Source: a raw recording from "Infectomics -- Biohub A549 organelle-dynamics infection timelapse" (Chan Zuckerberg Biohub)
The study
A collection of 3D timelapses of live A549 human lung adenocarcinoma cells carrying fluorescent organelle reporters, imaged on Mantis, a combined label-free and light-sheet fluorescence microscope, uninfected or infected with Zika or dengue virus. For this marker, dengue and uninfected fields are listed.

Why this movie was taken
It is one of 12 dengue fields (MOI 5), from well B2; fields of one well can overlap, so they are not independent replicates. Nobody chose it for what it shows. Top panel: fluorescence, green = SEC61B (endoplasmic reticulum). A viral sensor (magenta) is listed, but this well shows only background there, so the cells appear to lack it and no channel reports which cells are infected. Bottom panel: label-free phase of the same field, one plane. 0.182 µm per pixel; 50 frames, 26.6 min apart, from 3.5 to 25.24 h after infection (taking the archive's time as the first frame). Fluorescence is a projection that may not span the cells' whole depth, with gamma 0.7 and fixed contrast; the brightest parts can saturate. Bleaching, drift and focus are uncorrected.

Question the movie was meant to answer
Do the ER signal and the cells' appearance in phase change over these hours after dengue virus was added, and if so, how, when and in which cells?

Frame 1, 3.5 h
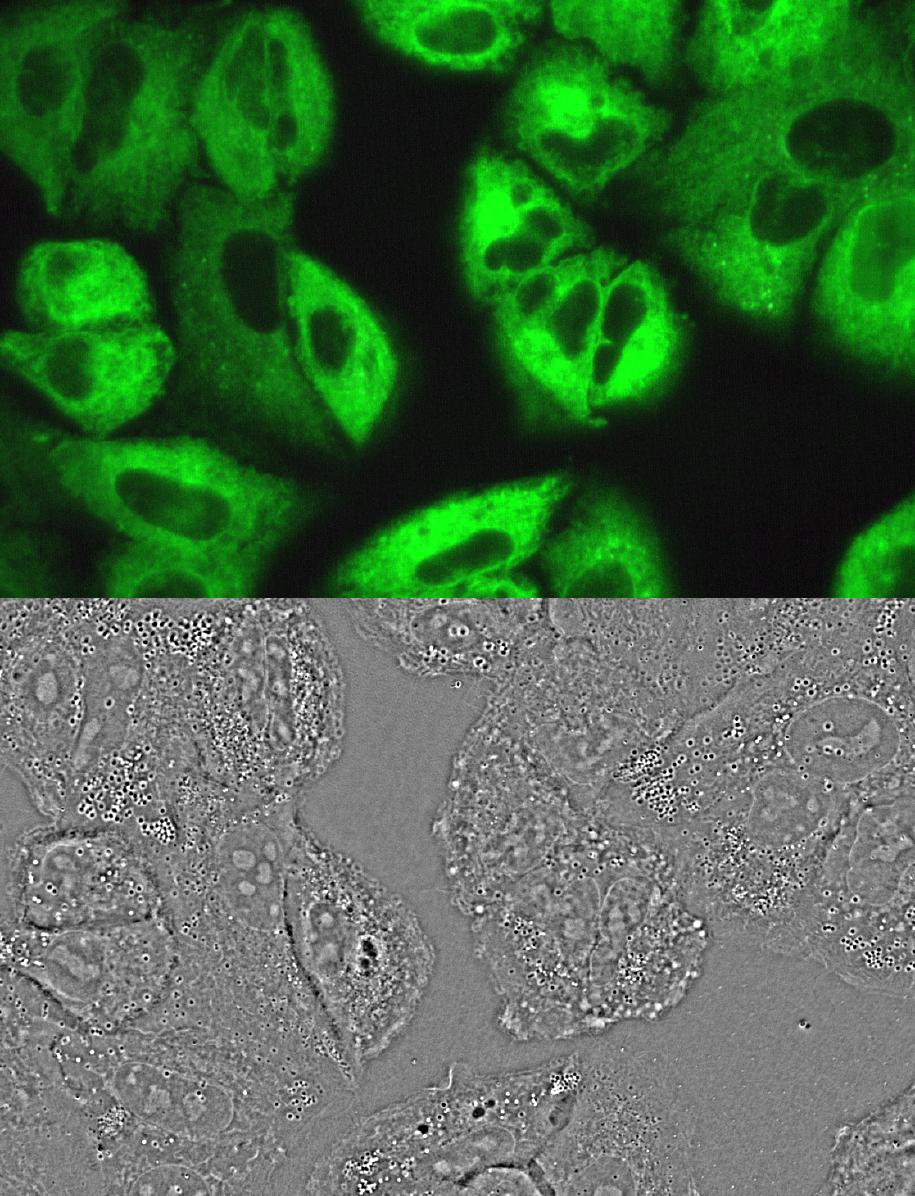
These are A549 lung epithelial cells carrying SEC61B, a tail-anchored membrane subunit of the translocon, the channel through which new secretory and membrane proteins enter the ER. The reporter therefore marks ER membrane, including the nuclear envelope. Dengue depends on this organelle: in other work, its RNA is translated there as one polyprotein, viral proteins fold ER membrane into replication vesicles, usually near the nucleus, and new virions bud into the lumen. The movie asks whether that takeover visibly reorganises the ER or harms the cells.

At 3.5 h the cells look alive and mostly well spread, in patches with open substrate between them. SEC61B fills the cytoplasm, rims the nuclei and leaves their interiors dark, while phase shows clear nucleoli and many small refractile granules, probably lipid droplets and other vesicles. SEC61B level differs greatly between neighbours, probably through uneven reporter expression and cell thickness. A tight central cluster already has dense ER masses beside lobed or multiple nuclear profiles. Those masses probably predate infection, since extensive viral membrane remodelling usually comes later, but one frame cannot settle this. Nothing identifies which cells are infected, so each cell's later change must be judged against this starting state.

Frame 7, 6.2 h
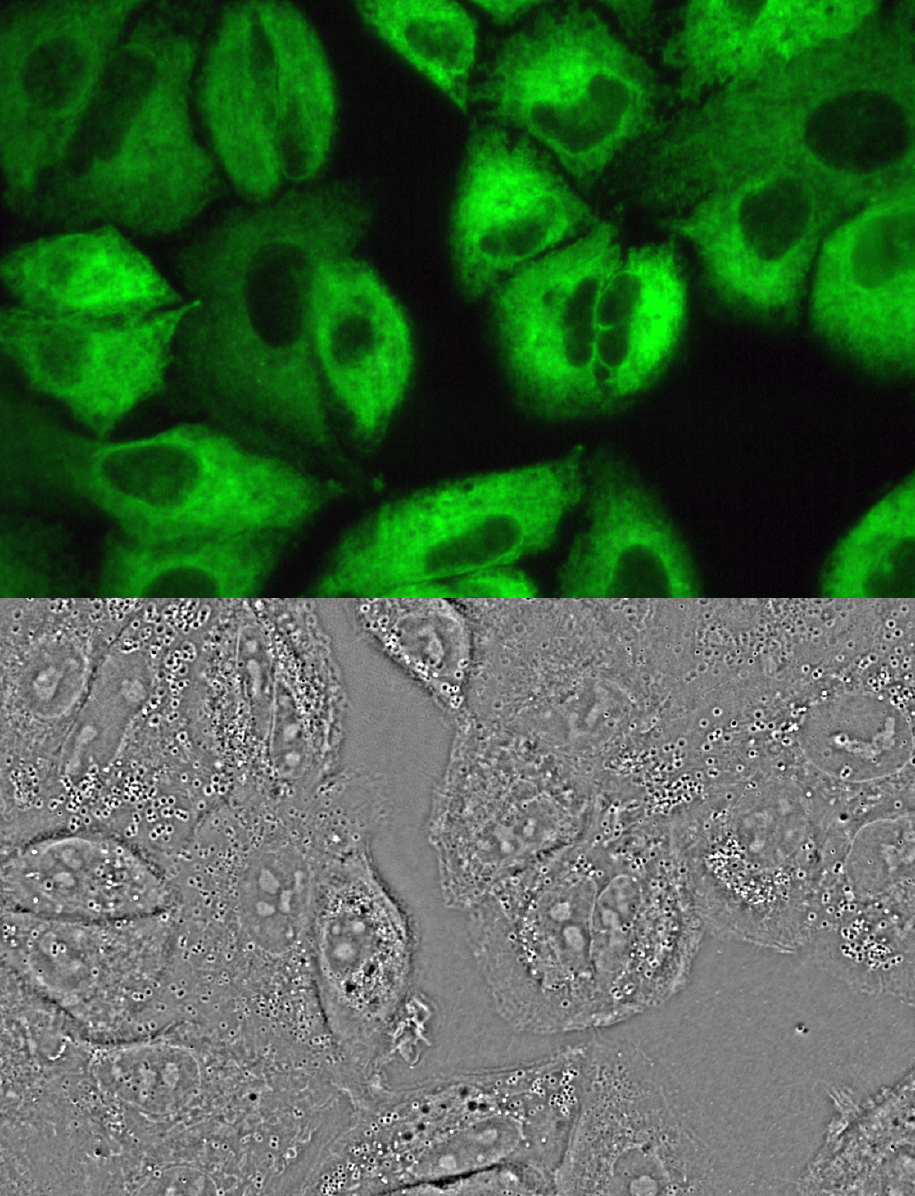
The cells are still settling and moving rather than showing a recognisable dengue takeover of the ER. The central cluster has flattened: its granular, knobbly margin in phase has given way to a thin, smooth lamella, and its nucleoli are clearer. In the triangular cell the dense SEC61B mass has become more even, probably as spreading thins the cytoplasm, though bleaching or focus could contribute. That loosening supports the earlier view that these masses were not viral remodelling.

In the adjoining pair, the nuclei now lie flattened against each other, and SEC61B bars crossing one are probably nuclear envelope folds. The dim cell across the gap pushes out a broad lamella from about 5.7 h. Its lens-shaped neighbour starts with phase-dark vacuoles about 2.5 µm wide beside the nucleus, shrinks them to under 2 µm by 4.9–5.3 h, and withdraws its tail by 6.2 h beside a crumpled fold, probably a membrane ruffle. Vacuoles present at 3.5 h are probably ordinary fluid-filled endosomes rather than a viral effect. Elsewhere SEC61B remains diffuse, with no lasting new perinuclear accumulation, and no cell is visibly dying. Early viral translation could be under way unseen.

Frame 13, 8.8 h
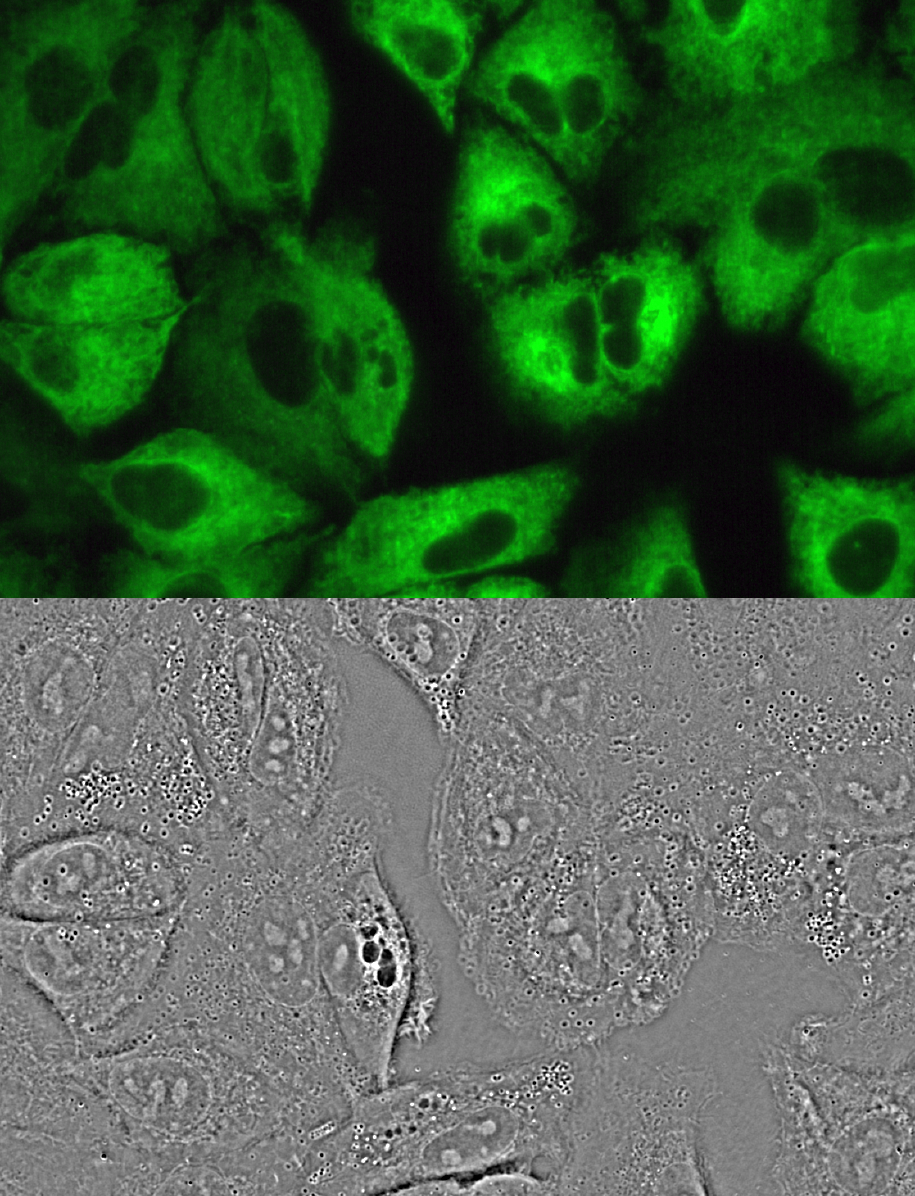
The lens-shaped cell is vacuolating again, and more strongly. The phase-dark droplets of about 1.8 µm that it held at 6.2 h have given way from about 7.5 h to larger ones beside the nucleus, up to about 3.4 µm at 8.8 h, so they probably swelled and fused. Their lumens exclude SEC61B, and the ER is displaced around them. Low-refractive-index fluid in macropinosomes or late endosomes is a likely content, though swollen ER cannot be excluded. Crumpled folds recur at this cell's margin and appear transiently at other free edges, as membrane ruffles do, and ruffling could feed macropinocytosis. Flaviviruses can induce vacuoles, but this cell was already vacuolated at 3.5 h and uninfected A549 cells can hold such vacuoles too, so this is weak evidence for dengue.

In the central pair, the left cell gathers SEC61B into a whorl-like patch beside its nucleus from about 7.9 h, while its partner's dense patch persists. The ER margin looks more frayed within the smooth lamella. The persistent inward bar supports a nuclear fold. Most other cells keep diffuse ER, and none is visibly dying.

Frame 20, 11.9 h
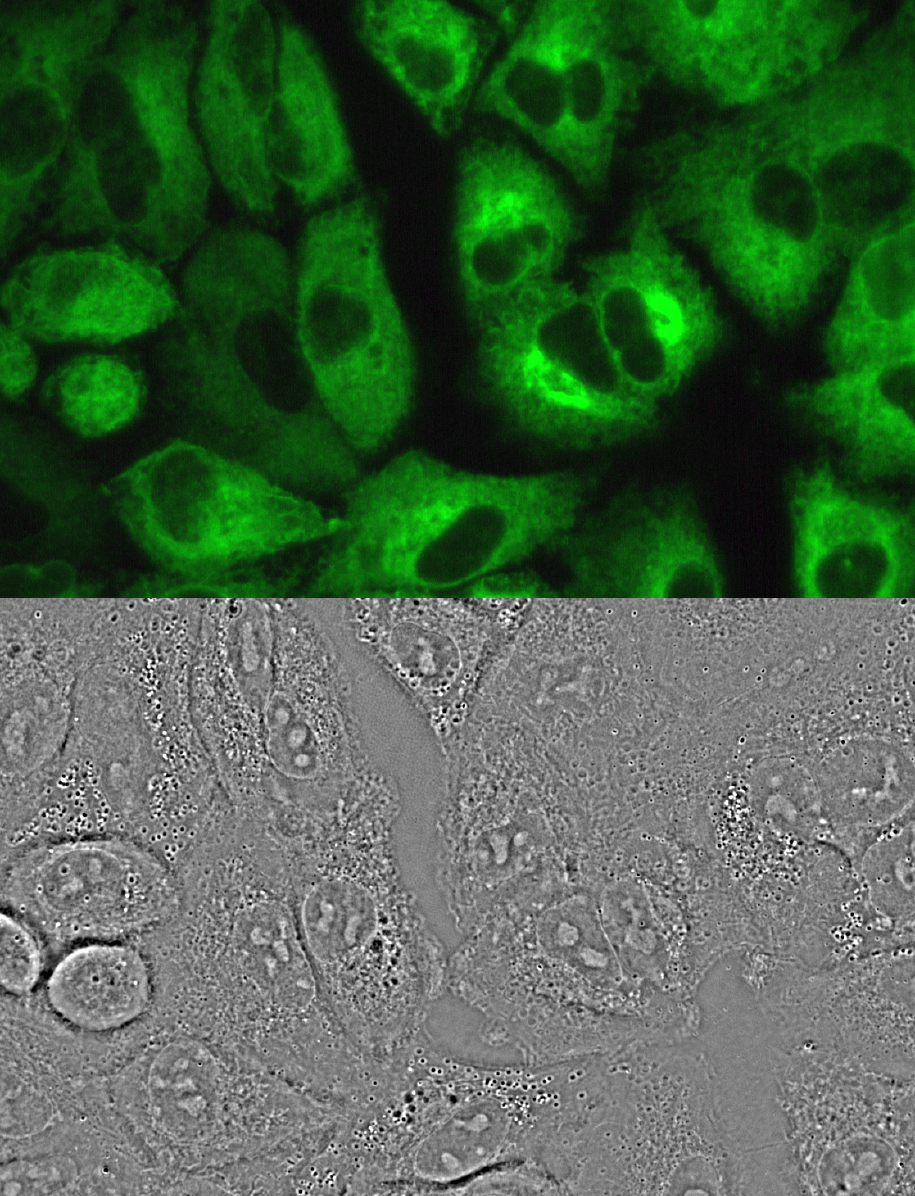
The ER is condensing beside the nuclei of the central pair, while a cell at the left completes division. In the pair, the left cell's whorl-like SEC61B patch becomes a dense crescent by 10.6 h and persists, and its partner's mass tightens against its nucleus by 11.9 h. Place and timing fit early dengue remodelling. However, these cells had dense ER from the start, and their mirror-image masses could instead reflect sister-cell polarity or local thickness as their lamellae spread, so I would call them candidates only.

The lower cell of the left pair retracts by 11.0 h, rounds up by 11.5 h and appears as two round bodies by 11.9 h, most likely mitotic daughters rather than dying cells.

The vacuolated cell recovers: its large vacuoles shrink from about 10.6 h to small droplets, and ER refills the space as it spreads. Reversibility favours transient fluid uptake over progressive viral vacuolation. Most neighbours keep diffuse ER and spread further into the gaps.

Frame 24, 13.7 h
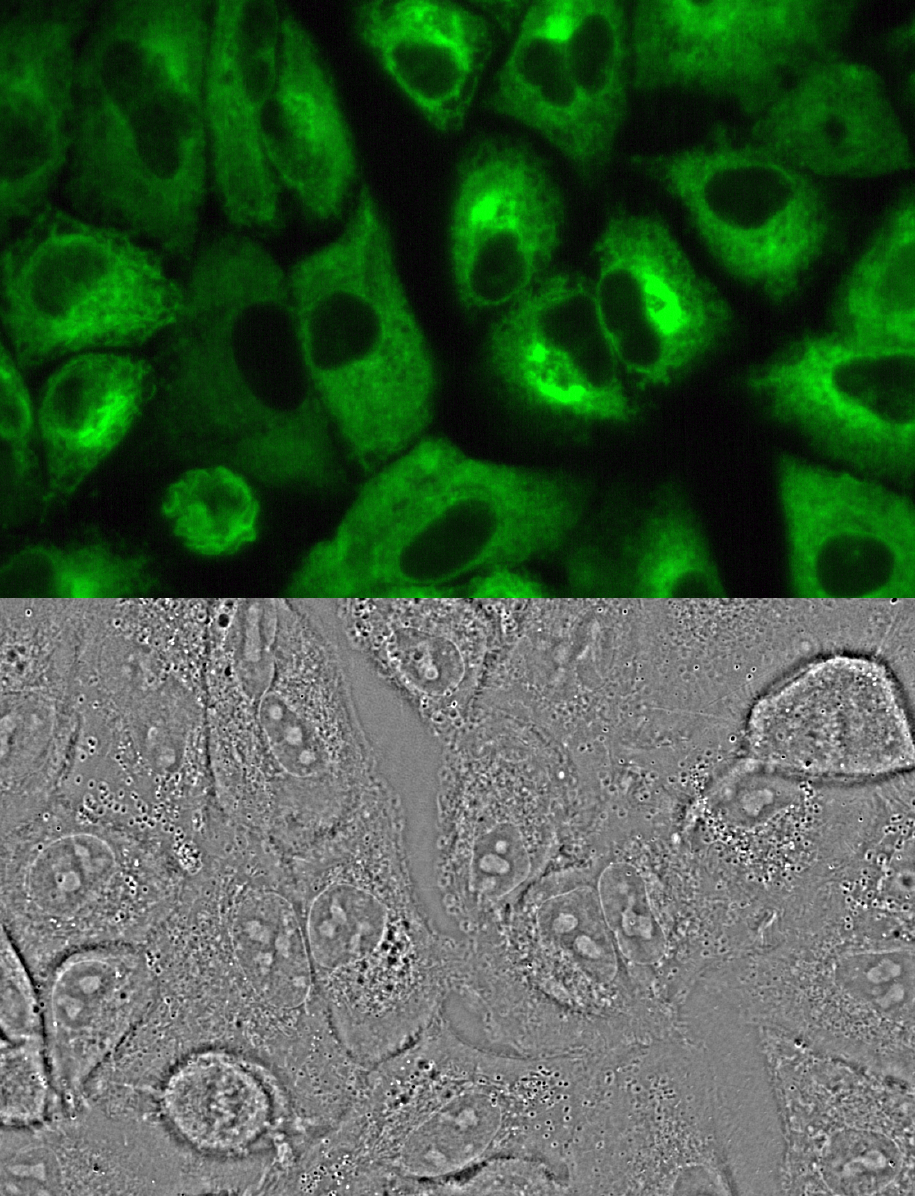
Two more cells are probably entering mitosis, while dense juxtanuclear ER persists in the central pair and tightens in the cell above it. The spindle-shaped cell below the dim, broad cell keeps a clear nucleus until 12.8 h, then loses its nuclear outline and nucleoli by 13.3 h. By 13.7 h it has rounded up, trailing material that is probably retraction fibres, with SEC61B in curved cortical sheets. This fits nuclear envelope breakdown and displacement of ER by the spindle and chromosomes. The upper-right cell similarly loses its nucleoli and clear nuclear outline, and contracts.

The rounded bodies at the left respread and show nucleoli, confirming mitotic daughters. One regains dense ER beside its nucleus. Daughters in an uninfected field of this experiment form similar dense crescents soon after dividing, so division alone can produce such asymmetry.

In the cell just above the central pair, SEC61B gathers into a compact patch against the nucleus by 13.3–13.7 h, making it a third candidate for dengue remodelling. Golgi-side polarity or local thickness remain alternatives. Most neighbours keep diffuse ER; no cell is clearly dying.

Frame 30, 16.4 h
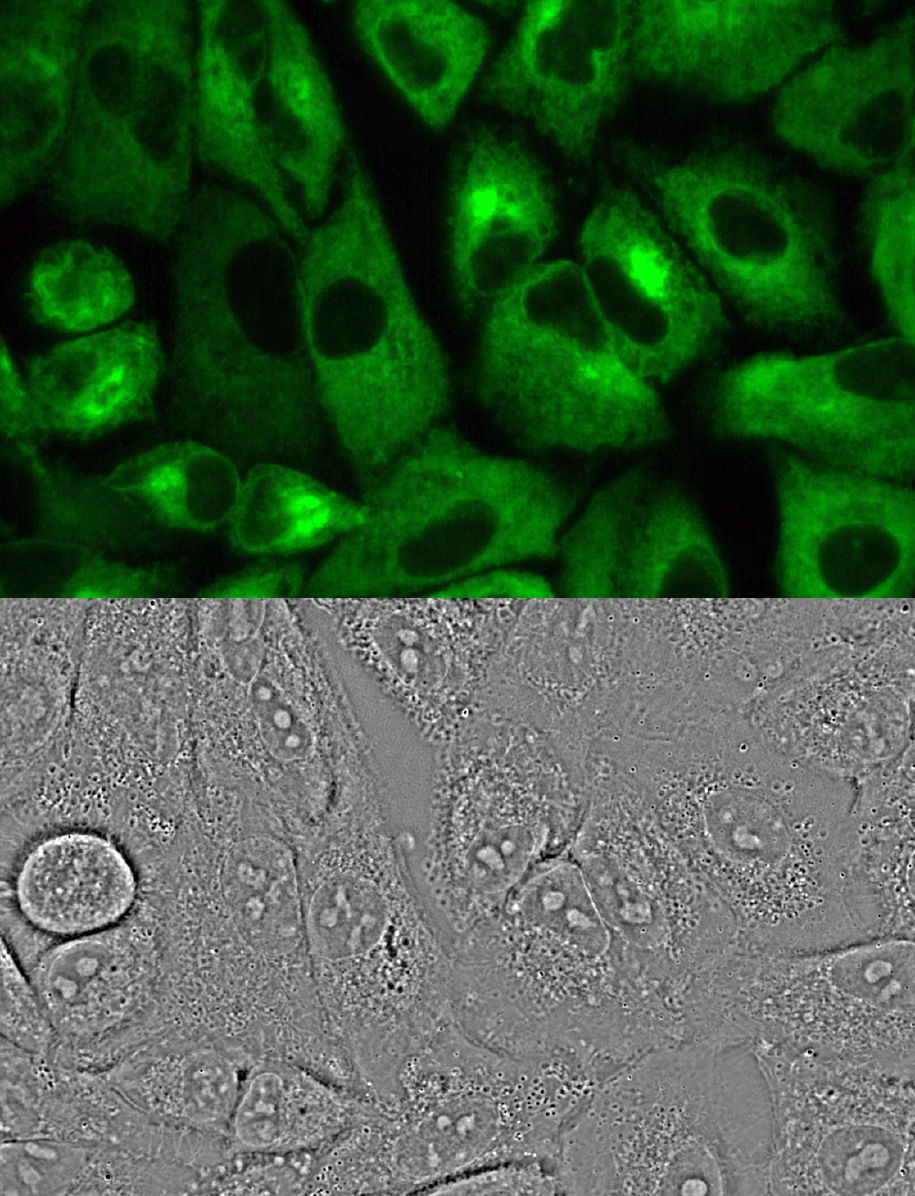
The central pair's dense ER proves reversible, which weakens the case that it was dengue remodelling. The right cell disperses its SEC61B mass between 14.6 and 15.0 h, then gathers one beside its nucleus again by 16.4 h; the left cell disperses most of its mass between 15.9 and 16.4 h. Each time, SEC61B extends to a smooth cell edge, in the left cell filling a lamella phase already showed. Since the two cells switch at different times, a field-wide focus change cannot explain this. In other cells, flavivirus ER clusters also move and gather at the nucleus without needing microtubules or actin, but the perinuclear clusters, once formed, are reported to grow and merge [PMC10754076]. Rapid dispersal therefore fits ordinary redistribution of ER, or a change in cell height, better than an established viral compartment. The mechanism is not visible here. The cell above keeps its compact patch throughout.

Division continues: the two cells suspected of mitosis each give two bodies by 14.1 h, which respread and regain nuclei. The lower daughters then build dense juxtanuclear ER. At the left, another cell rounds up by 16.4 h, losing its nuclear outline and nucleoli, probably entering mitosis. None is clearly dying.

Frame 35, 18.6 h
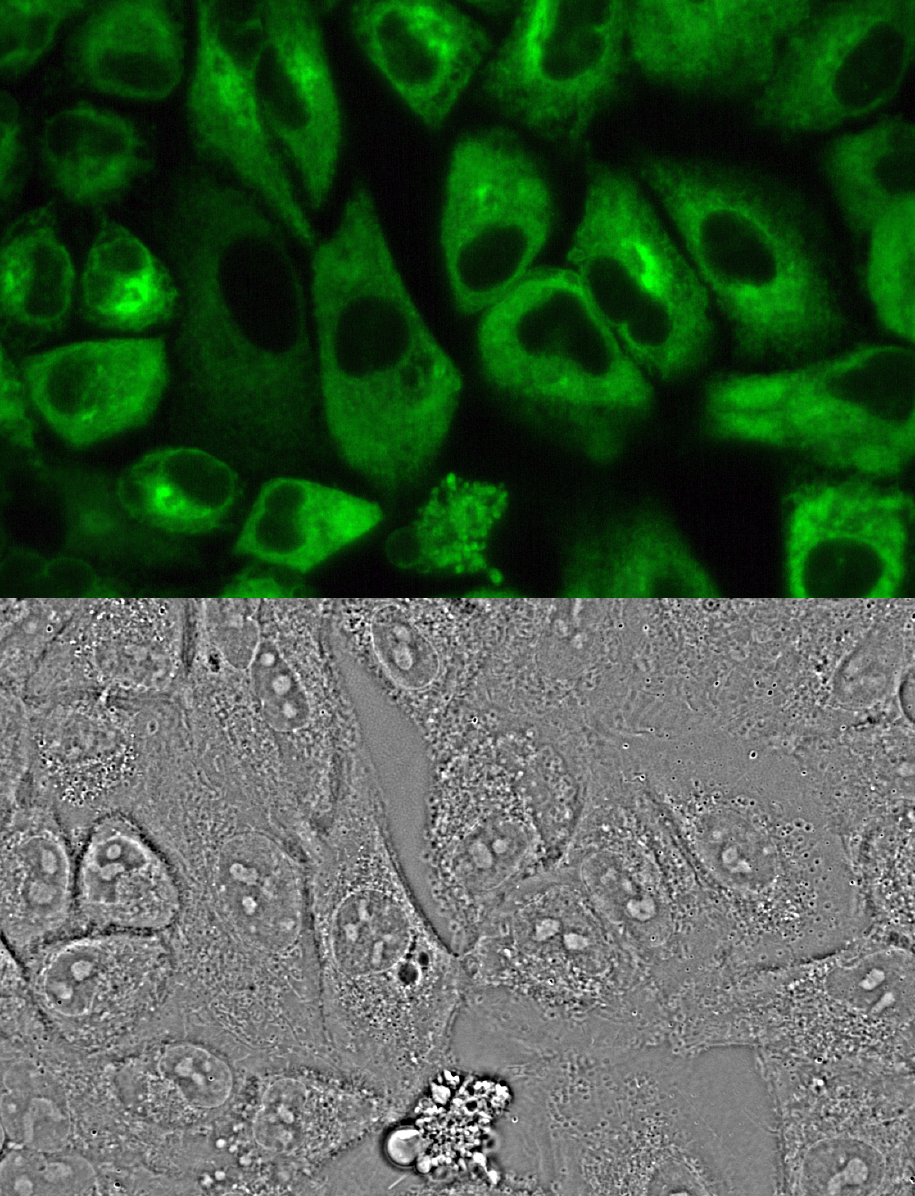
The first clear cell death occurs next to the lower daughter pair, and it looks apoptotic. The cell is spread with an intact nucleus at 17.3 h, but by 17.7 h it has collapsed into a blebbing mass. Its SEC61B-marked ER breaks into globules, and a pale bubble swells beside it by 18.1 h. Caspase-driven actomyosin contraction is probable; dengue can cause apoptosis, but one death without an infection marker cannot be assigned to it.

The cell above the central pair disperses most of the compact ER patch it had held since about 13.3 h by 17.7 h. The pair's right cell thins its mass by 18.6 h, one lower daughter disperses hers by 17.3 h, and a left-hand daughter of the 11.9 h division hers by 18.1 h, so dense ER keeps proving reversible.

In the kite-shaped cell, probably the one that vacuolated earlier, droplets enlarge again to about 3 µm and exclude SEC61B by 18.1 h. Division continues at the left: the rounded cell splits by 16.8 h, and a dim cell above it by 18.1 h. Their daughters respread, and one from the 16.8 h division gathers dense SEC61B beside its nucleus from 17.3–17.7 h.

